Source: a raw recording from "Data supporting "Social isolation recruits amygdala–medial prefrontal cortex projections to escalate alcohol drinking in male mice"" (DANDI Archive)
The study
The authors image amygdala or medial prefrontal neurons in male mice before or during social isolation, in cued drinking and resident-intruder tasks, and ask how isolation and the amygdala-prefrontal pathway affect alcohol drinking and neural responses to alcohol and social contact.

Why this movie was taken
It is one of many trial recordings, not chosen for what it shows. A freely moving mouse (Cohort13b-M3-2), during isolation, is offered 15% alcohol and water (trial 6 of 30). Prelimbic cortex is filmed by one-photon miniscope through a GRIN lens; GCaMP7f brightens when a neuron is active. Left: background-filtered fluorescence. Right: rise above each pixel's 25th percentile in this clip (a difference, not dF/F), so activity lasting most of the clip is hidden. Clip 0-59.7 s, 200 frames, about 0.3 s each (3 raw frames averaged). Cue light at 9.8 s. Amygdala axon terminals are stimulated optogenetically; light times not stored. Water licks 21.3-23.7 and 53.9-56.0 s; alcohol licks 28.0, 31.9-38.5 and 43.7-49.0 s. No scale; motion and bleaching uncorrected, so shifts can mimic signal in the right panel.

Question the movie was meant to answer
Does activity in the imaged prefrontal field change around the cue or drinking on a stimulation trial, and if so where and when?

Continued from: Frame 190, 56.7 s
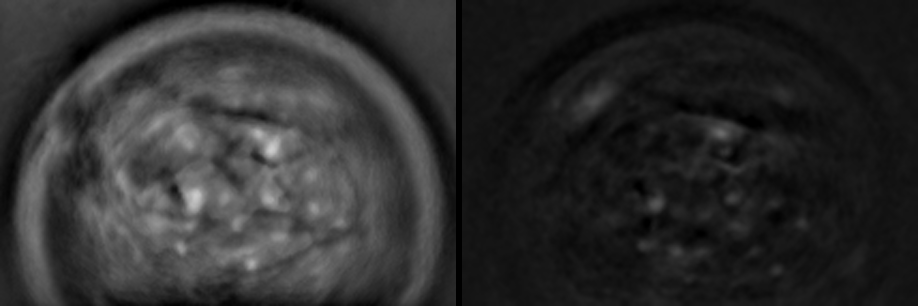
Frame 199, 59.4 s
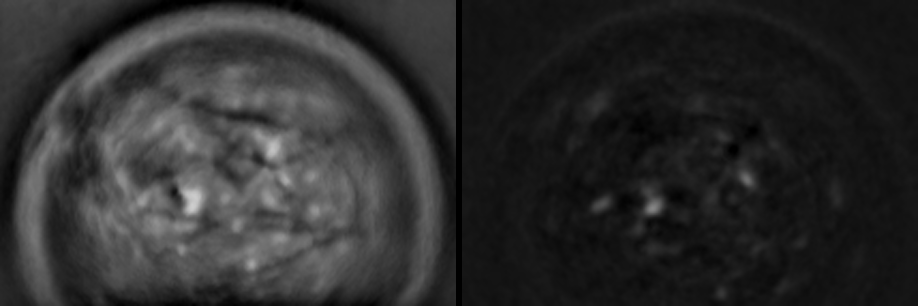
A few prelimbic neurons start new bouts after the last recorded lick (56.0 s), so drinking is not required for them to fire. A bright spot below and left of centre is dim at 58.2 s, climbs from 58.5 s and is brightest at 58.8 s, probably from a rapid spike burst. It lies slightly below the cell that fired before the water lick and above the strong alcohol-bout neuron, so it is probably a third, overlapping neighbour. The part just above it brightens at 58.8 s and weakens by 59.4 s. The pre-lick link of the earlier cell is therefore not directly contradicted.

A cell farther left, at the site active after the cue, appears at 58.8 s and is strong by 59.1 s. The elongated cell below the long-active site, probably the one seen early on, rises from about 57.3 s and is brightest from 58.5 s. The weak patch between the long-active site and the vessel fades gradually after the vessel has settled, which fits slowing activity more than displacement.

Across the trial, small groups changed around the cue and drinking, but none tracked one event reliably. No shared rise of many cells marked stimulation, while a diffuse, field-wide change would be removed by the background filtering; subtler effects cannot be judged without light times.

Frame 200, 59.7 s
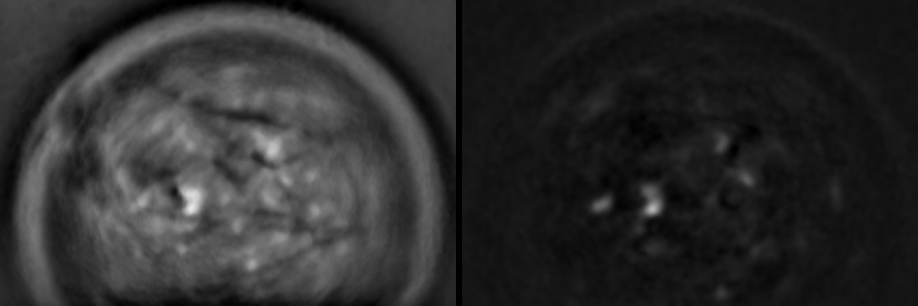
The small group of prelimbic neurons that became active after drinking is still firing as the clip ends. The bright spot below and left of centre and the cell farther left both brighten in place from 59.4 to 59.7 s, so calcium is probably entering again with new spikes. The elongated cell below the long-active site dims slightly, perhaps as its firing slows.

The neighbour just above the bright spot brightens again too. All three rose at 58.8 s, were weaker at 59.4 s and are stronger now, so they may be firing in repeated short bursts with some shared input, although light from the bright spot could leak into its immediate neighbour. The tissue there is nearly still, so movement is a poor explanation.

At the long-active site, a bright patch appears beside a dark one, which fits displacement better than a new bout. These rises come over three seconds after the last recorded lick, so they add no evidence for a drinking response, and most of the field stays quiet. With only one final frame, their duration cannot be judged.

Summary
Prelimbic pyramidal neurons and interneurons fire in bouts. Calcium enters with their spikes and brightens GCaMP7f, which then fades as calcium is cleared. In slice work, amygdala axons excite prelimbic cells directly and restrain them through feed-forward inhibition [PMC9803354].

Here activity stayed sparse and changed membership throughout. One neuron began a long bout around 4.8 s, before the cue (9.8 s), was fading by 15-18 s and neared baseline by about 27 s. A few cells joined at 10.2-13 s and most had quieted by 16 s, and a central neuron fired from 16.2 s. Small groups rose around the first water licks (21-24 s) and most densely around and after the first alcohol lick (27.6-30.3 s). Others fired during alcohol licking (32.7-37.5 s), together in the pause (41.7-42.6 s) and in the second bout (44.7-49.2 s); weaker but equally widespread activity followed it (49.5-50.7 s). Lower-left cells fired again from 53.1 s and from 58.5 s, after the last recorded lick. Tissue shifts accounted for many vessel-edge changes and some dark patches.

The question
Partly. Activity changed in scattered cells below the upper vessel around the cue (10.2-13.2 s), water (21.0-22.8 s), first alcohol contact (27.6-30.3 s), the alcohol lick bouts (32.7-37.5 s, 44.7-46.8 s) and just after them. The clustered rise at 28-30 s is the clearest change, but some of it preceded the lick. Comparable bouts before the cue (4.8-6.9 s), between events (16.8 s) and after drinking (59.4-59.7 s) mean that one trial cannot establish responses to cue, alcohol or water. An unstimulated trial of the same mouse before isolation shows similarly scattered turnover. No shared rise of many cells marked stimulation. Without light times or a matched unstimulated trial during isolation, its effect cannot be judged; diffuse field-wide changes are filtered out and continuously active cells are hidden.

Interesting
1. Some neurons stayed bright for many seconds: the cell under the vessel from 4.8 s until after 20 s, and a lower-left cell from 34.2 s to about 48 s, with a rebound at 42.6 s between lick bouts. This could mean persistent firing that holds a behavioural state. I am fairly sure the bouts are real, but not what they do. Testing: extract motion-corrected traces, estimate spikes and align them with behavioural video.

2. One lower-left cell, at the same place each time, started near 25.2, 42.0 and 53.1 s, about 2.8, 1.7 and 0.8 s before licks of alcohol, alcohol and water. It could signal approach or lick preparation. Confidence is low to moderate, because it was silent before the licks at 21.3 s and already fading before those at 31.9 s. Testing: align all 30 trials to approach and lick onset, compare fluids, and use shuffled times to estimate chance.

3. At least two, probably three, adjacent lower-left cells fired at different times: the strong alcohol-bout neuron (28.2, 31.2, 34-48 s), the pre-lick cell just above it, and a spot between them from 58.5 s. They could form a local group with shared input, since the first two rose together at 42.0-42.3 s. Confidence is low for the grouping, and moderate that the spot at 58.5 s is a separate cell. Testing: separate the cells, track them across trials and compare their correlations with distance-matched pairs.

